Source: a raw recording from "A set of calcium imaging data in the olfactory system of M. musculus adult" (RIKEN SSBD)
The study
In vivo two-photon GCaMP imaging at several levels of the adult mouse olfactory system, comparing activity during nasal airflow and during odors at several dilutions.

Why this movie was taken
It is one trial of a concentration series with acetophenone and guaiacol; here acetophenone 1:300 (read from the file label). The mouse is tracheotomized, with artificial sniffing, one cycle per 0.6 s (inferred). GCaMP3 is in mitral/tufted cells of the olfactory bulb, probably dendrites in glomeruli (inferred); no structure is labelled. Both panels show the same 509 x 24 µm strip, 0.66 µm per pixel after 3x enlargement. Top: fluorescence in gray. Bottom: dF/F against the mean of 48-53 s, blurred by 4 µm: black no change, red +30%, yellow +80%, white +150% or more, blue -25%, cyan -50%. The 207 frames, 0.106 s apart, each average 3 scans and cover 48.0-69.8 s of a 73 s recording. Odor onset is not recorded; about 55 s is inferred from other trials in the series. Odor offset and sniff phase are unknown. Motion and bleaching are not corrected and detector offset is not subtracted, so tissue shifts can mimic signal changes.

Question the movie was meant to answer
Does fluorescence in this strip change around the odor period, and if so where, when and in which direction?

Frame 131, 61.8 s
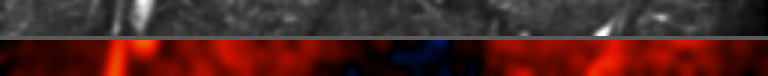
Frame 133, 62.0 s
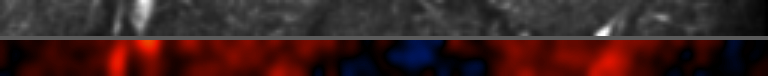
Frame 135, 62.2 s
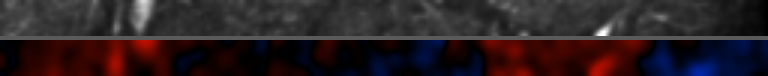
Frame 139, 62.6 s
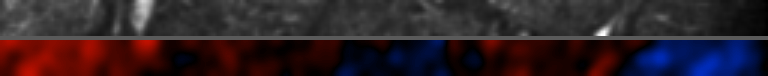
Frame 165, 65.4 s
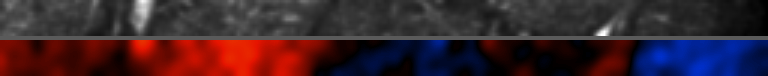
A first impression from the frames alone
A domain the odor did not visibly excite gains sniff coupling and a raised floor after the odor. Seen: before the odor this neuropil swung by about 10%. During the odor it sat near or just below rest with reduced rhythm. From 61.8 s, and on every cycle from 63.0 s, its GCaMP3 signal crests near 22-26% with troughs of about 6-11%, still continuing at 69.8 s. The crests stay on the pre-odor clock (54.6 s plus 25 cycles of 0.6 s gives 69.6 s), so gain and level changed but not timing. The change stops at the core border. Inference: rebound from inhibition, facilitated sensory input, or higher airflow once odor delivery ends. A flow change alone does not easily explain why the dark end, well coupled before the odor, stops following the sniff at the same time. The earlier summary says the increase follows every odor and dilution, which favours a delivery-related or network cause over an acetophenone-specific one.

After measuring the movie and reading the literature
A bystander patch follows airflow more after odor
In one mouse's smell centre, in all five odor trials examined, a patch that the odor did not visibly excite was brighter and followed each artificial sniff more strongly from soon after the odor ended until the film stopped about seven seconds later; why is untested.

What cannot be tested comes first: no blank switch, flow trace, reference dye, sensory-terminal movie or second mouse is available, and the source paper could not be opened. The change is seen; its cause is not.

Before odor, the middle mitral/tufted domain brightened a little on each artificial sniff. Afterwards it sat higher and swung harder. In the main movie swing went from 17% to 30% and level from 0 to +27%, with one clock (shift +14 ms). Swing gain was 1.3 to 2.0 in 5 of 5 trials, two odors. The floor cleared every pre-odor cycle mean in all 11 cycles of each acetophenone trial, but in only 7 and 5 of 11 cycles in the guaiacol trials. This is one domain in one mouse. Motion, saturation, repeated frames and averaging do not explain the swing; a small focus shift may add to the level.

The return of the rhythm was not an offset event in the 3 acetophenone trials, where swing doubled within the odor. In the 2 guaiacol trials it stayed low until the odor ended.

The neighbours are mixed. The core lost swing in 5 of 5 trials and the right end in 4 of 5. That suggests redistribution: depressed glomeruli answer airflow weakly and inhibit the middle less. But the third patch, more strongly excited than the core, did not lose swing in any trial, nor did the bright process, and the column-wise relation holds in only 3 of 5. I keep redistribution as the leading guess at about 40%, not as a finding.

Guaiacol 1:300 looked like a natural test: the right end stays bright and the middle rises late. Its raw correlation of about -0.95 shrinks to -0.69 after detrending and -0.25 on differences, and the far left correlates almost as negatively. It is one trial and lingering guaiacol could do the same.

Other results also cut against simple accounts. Deeper suppression went with a smaller rise (r = +0.93 between odor and post-odor level, n = 5), opposite to simple rebound. Middle gain tracks far-left gain (r = 0.97), which favours a shared factor such as flow, yet not core gain (-0.03). One opened paper finds little evidence for lateral inhibition behind suppressed mitral/tufted calcium.

Nearest opened result: rebound firing after odor in inhibited juxtaglomerular neurons. What is left as new is a sniff-locked gain in an unexcited mitral/tufted domain while the core loses its own. It may already be plotted in Iwata et al. 2017, the likely source.

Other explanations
1. Higher airflow or valve effect after odor (about 20%). For: present in 5 of 5 trials for two odors; middle and far-left gains covary (r = 0.97-0.98, n = 5), so a shared factor scales both; third patch and bright process also gain. Against: far-left gain is only 0.78-1.35; core loses in 5 of 5; middle swing already recovers during acetophenone. Needs a flow trace; flow plus adaptation elsewhere is not excluded.

2. Intrinsic rebound after inhibition (about 15%). For: swing is suppressed in odor in 5 of 5 and overshoots after; rebound published in bulbar interneurons. Against: deeper level suppression went with a smaller rise (odor level against post level r = +0.93, n = 5), the opposite of simple rebound; but odor and trial order are confounded and scattered neighbour light may hide suppression.

3. Lingering low odor exciting the domain, or facilitated terminals (about 15%). For: slow, lasts to the film's end. Against: no excitation at 1:2700 during odor; two odors alike. Not excluded at lower concentration.

4. Focus shift, bleaching, baseline or display (about 5%). Against: pixel, texture, jitter and border tests. For: bright landmark level shifts by +9, +5, +1, +8, -7%, and the landmark itself carries sniff signal, so it is no inert reference; part of the level rise could be a z-shift. Remaining about 5%: other, including arousal or centrifugal change.

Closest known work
Nearest opened: PMC3578271 (passages), mouse juxtaglomerular neurons; 4/7 odor-inhibited cells fire above pre-stimulus level after odor, plus OFF cells. Same: rise above baseline after odor. Differs: interneuron-layer cells, 2 s pulses. Left as new: larger sniff-locked swing in mitral/tufted neuropil of an unexcited domain, with swing loss in the core.
PMC4585128 (passages): 30 s odor depresses later glomerular odor responses for minutes, attributed to sensory neurons; tested with odor, not airflow.
PMC11908152 (passages): more excitation goes with more suppression of other mitral/tufted glomeruli; no match for rebound or odor offset.
PMC8059884 (passages): suppressive calcium responses nearly always come with suppressed glutamate input, with little evidence for lateral inhibition; this counts AGAINST the leading explanation.
PMC13116878 (passages): airflow-driven responses differ between glomeruli; cites Iwata 2017.
PMC3027679 (passages) and PMC7378796 (passages): airflow or sniff locking in the bulb; no post-odor gain in the passages read.
PMC12506969 (passages): only its reference list matched.
PMC6596515: not available.

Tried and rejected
Motion as cause of the swing (rejected). Pure baseline scaling (rejected: x1.13-1.54 remains, but only x1.13 in guaiacol 1:300 and dependent on the unknown detector offset). Uniform flow change as the sole factor (rejected if gain is linear). Abrupt start at 61.8 s (rejected for acetophenone 3 of 3; guaiacol 0 of 2). Rebound scaling with suppression (came out opposite). Excited-domains-always-lose rule (rejected). Timing change: middle-minus-left lag moved by about 13-17 ms in the four trials printed in a check, own-clock shift -8 to +21 ms, not claimed. Acetophenone dose dependence (+32, +27, +16%) confounded with trial order. Decay: hinted in two trials, film ends too early.

Averaging: each frame is 3 scans, about 5.7 frames per cycle. This dampens swings equally before and after; fits at one clock agree with raw crest/trough, so it cannot make a sustained gain. Averaging over x 175-300 does not create it either: both halves gain (0.081 to 0.149 and 0.090 to 0.157). Gamma inversion and black level change percentages; an additive offset cancels from raw swing gain. The excerpt ends at 69.8 of 73 s.

